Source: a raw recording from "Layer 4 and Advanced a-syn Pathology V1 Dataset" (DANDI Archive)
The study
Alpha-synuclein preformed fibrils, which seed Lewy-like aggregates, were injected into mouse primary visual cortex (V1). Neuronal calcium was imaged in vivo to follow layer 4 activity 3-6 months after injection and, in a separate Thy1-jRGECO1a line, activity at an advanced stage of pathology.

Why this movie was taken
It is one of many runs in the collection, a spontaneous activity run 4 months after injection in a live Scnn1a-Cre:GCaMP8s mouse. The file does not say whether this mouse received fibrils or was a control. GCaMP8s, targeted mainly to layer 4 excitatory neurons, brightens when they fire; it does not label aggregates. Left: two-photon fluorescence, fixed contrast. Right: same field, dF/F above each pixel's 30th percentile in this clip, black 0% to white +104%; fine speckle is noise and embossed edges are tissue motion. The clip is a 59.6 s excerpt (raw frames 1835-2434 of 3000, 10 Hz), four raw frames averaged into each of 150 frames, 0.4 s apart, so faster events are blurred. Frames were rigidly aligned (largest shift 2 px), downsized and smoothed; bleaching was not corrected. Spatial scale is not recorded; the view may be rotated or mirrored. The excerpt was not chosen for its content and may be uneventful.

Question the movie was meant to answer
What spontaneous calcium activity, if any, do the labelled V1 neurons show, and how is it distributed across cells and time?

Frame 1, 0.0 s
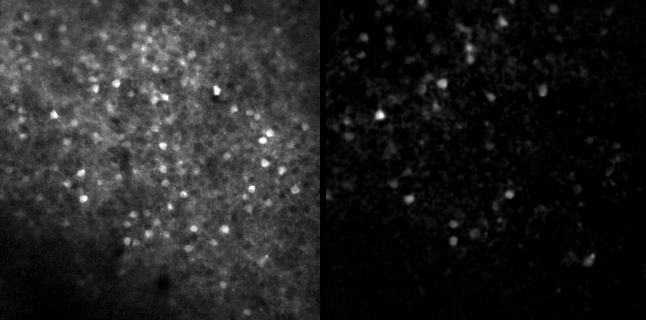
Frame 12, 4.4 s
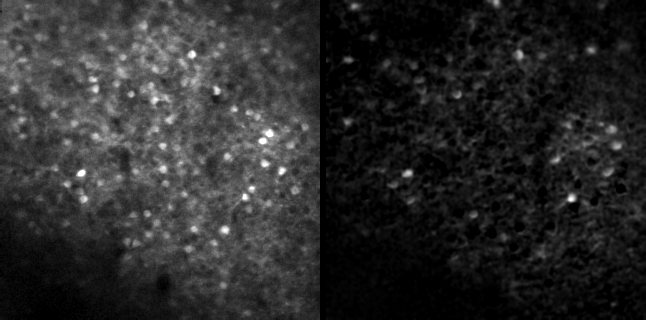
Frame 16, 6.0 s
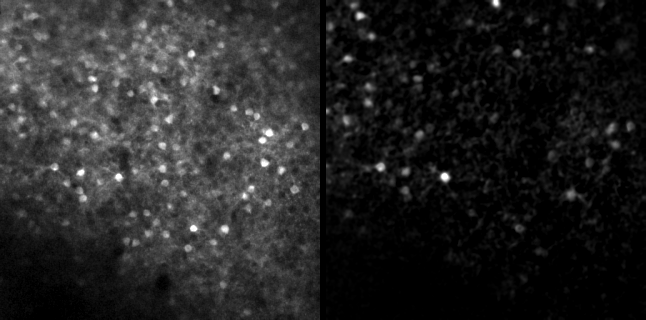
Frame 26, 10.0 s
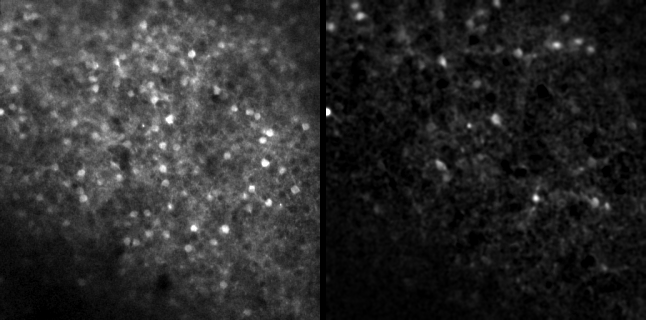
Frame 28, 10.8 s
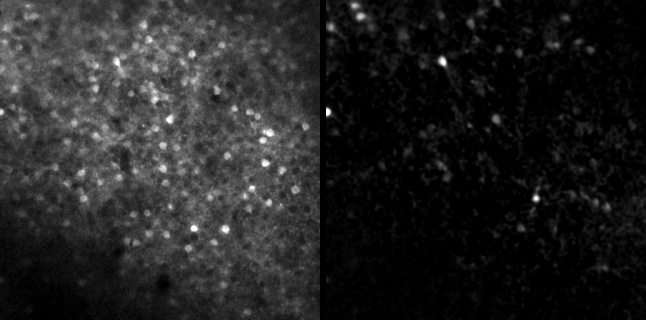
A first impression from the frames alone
The opening ensemble returns as a set at 37-42 s, at higher amplitude. Seen: almost the same locations are elevated at 0.0-1.6 s and at 37.2 and 40.8-42.4 s, but several are much stronger the second time. Earlier notes measured a pattern correlation of 0.74 between 0.0 and 42.0 s, above 99% of distant frame pairs. The low-amplitude version is already recognisable at 37.2 s, seconds before the strong bursts, so the set may be weakly recruited first and then amplified. Inference: a recurring layer 4 ensemble with variable gain, or cells sharing the same thalamic or state-dependent drive. It is one repeat, and the clip starts mid-event.

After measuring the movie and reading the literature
Neuron groups replay in similar order 41 seconds later
In one minute of recording from one mouse, most of the visual-cortex neurons active at the start lit up again about 41 seconds later, followed by a broadly similar succession of other neurons; two similar bouts of movement may explain it, but behaviour was not recorded.

Tests that could not be run, or went against this, come first. Behaviour and stimulus logs, a z-stack and the rest of the 300-s run are not available, so the cause is untested. Regressing out local tissue shifts nearly abolishes the recurrence, as the first reader's refuter asked. Shifts measured in a motion-free synthetic movie also remove much of it, so this settles nothing. A recurrence test on event onsets alone was not significant for active cells and marginal for all.

What is seen is still strong. Of the 25 most active opening cells, 18 return at 41-42 s above their usual level, and 15 of the top 25 are shared between windows where 2 are expected. The set is near baseline from 5 to 25 s, climbs from about 27 s, peaks near 42 s and is gone by 48 s. Greater strength the second time holds for all seven named cells, but for only 13 of 25 when the opening alone picks them. The set was not uniformly amplified.

The first reader missed that the aftermath returns too. At a lag of 41.2 s, 97 of 307 cells, and 43 of 70 active ones, resemble their own earlier trace; at 36 s only 10 of 307 do. With the opening cells and the opening seconds removed, the return persists at about 40 s. Coarse order is kept (rank correlation 0.66, 42 cells), but it weakens to non-significance in the nine strongest cells. Fine sequence is unproven. Five other clips show nothing alike.

Both passes contain tissue motion, then whole-field darkening, then a change of active cells. Displacement recurs even with active cells masked. Two similar behavioural or arousal bouts, with layer 4 subgroups tied to stages of them, is the simplest reading. Against it, a third motion episode at 20-23 s brought no such change.

A focus shift is the main artefact to fear, and non-cell texture and quiet cells do show weak recurrence. But quiet cells change five to six times less than active ones, vessel contrast does not follow the phases, and 23 of 25 cells rise faster than they fall. Averaging and baseline choice cannot produce a 41-s return; excerpting limits us to one.

The nearest paper opened, PMC10781645, found no minute-scale sequences in 19 visual-cortex sessions and suggested running speed explains slow rhythms there. What is left as new is one coarse repeat in one layer 4 field. Nothing follows about synuclein, since treatment is unknown.

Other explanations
1) Focal-plane (z) shift, about 12% as main cause, minor contribution likely. For: recurring tissue shift; non-cell texture recurs at the same lag (dendritic activity could also do this); quiet cells show repeat contrast changes, r=0.38; motion regression removes the effect. Against: those changes have SD 0.085 v 0.48 in active cells; one vessel's contrast is constant (0.344-0.349) and two others vary up to about 6% without following the A/B phases; soma profiles unchanged; 23/25 ensemble cells rise faster than they fall; the path does not retrace. No z-stack, so not excluded.
2) Looping light or other external stimulus of about 41 s, about 13%. For: one lag across groups. Against: labelled spontaneous; absent from five clips. Logs missing.
3) Intrinsic ordered layer 4 sequence independent of behaviour, about 8%. Against: motion-locked, one repeat, published visual-cortex data.
4) Coordinated slow fluctuations matching once by chance, about 7%: per-cell and identity shuffles reject independent traces, not a single coincidence between two slow population cycles.
Motion regression: 8 block shifts cut the lag peak 0.235->0.023, below every rolled control (lowest 0.044), and the 0 v 41 s similarity 0.36->0.10 (controls median 0.24, range from 0.04). Shifts from masked real movies give 0.073; shifts measured in a motion-free synthetic movie give 0.082 (rolled medians 0.14, 0.16). Activity leaks into the regressors, so the refuter is neither cleared nor decisive.

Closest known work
Nearest: PMC10781645 (passages opened), minute-scale oscillatory sequences in medial entorhinal cortex; 0 of 19 visual-cortex sessions had them, and it suggests slow visual-cortex rhythms reflect running speed. Same: recurrence over tens of seconds. Differs: sequences not found in visual cortex; mice on a wheel in darkness. Left as new: one clip in which layer 4 groups return once in coarse order at about 41 s.
PMC8376248 (passages opened): recurring spontaneous V1 ensembles, some cells locomotion-correlated; layer 2/3, across weeks.
PMC12021030 (passages opened): arousal-coupled spiking cascades including visual cortex, about 8-s cycle, abolished by locomotion; Neuropixels. Being abolished by locomotion does not fit a running-driven copy.
PMC5030095 (passages opened): layer 2/3 and 4 locomotion responses depend on context; excitatory cells were largely non-responsive in darkness, which counts against a movement drive if this run was dark.
PMC7318612 (passages opened): z-motion artefacts during running; mainly a problem for boutons.
PMC8643497 (passages opened): fibril-seeded S1 layer 2/3 hyperactivity and whisking-linked correlation; not applicable, treatment unknown.

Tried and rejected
Could processing make it? Excerpting: a 59.6-s clip allows only one repeat and starts mid-event, so periodicity and the opening onset cannot be judged; the raw run is 300 s. Four-frame averaging blurs events under 0.4 s and limits fine order, but cannot create a 41-s return. The display's 30th-percentile baseline was avoided: raw traces with neuropil factors 0, 0.5, 0.7, 1.0 all peak at 41.6 s (0.234-0.238), and removing slow drift gives 0.278 at 41.2 s. Rigid alignment leaves sub-pixel and axial motion, which could contribute. Repeated or spliced frames: none (smallest inter-frame difference 4.6 grey levels). Saturation 0.1% of pixels, so the brightest cells may be slightly clipped. No bleaching trend. Rejected or undecided: cross-session test (fields differ); onset-only recurrence (not significant to marginal); motion regression (against, but confounded); uniform gain (13/25). A combined regression with 28 regressors also removed the lag peak (0.235->0.03) and cut the 0 v 41 s block to the 96.8th percentile.

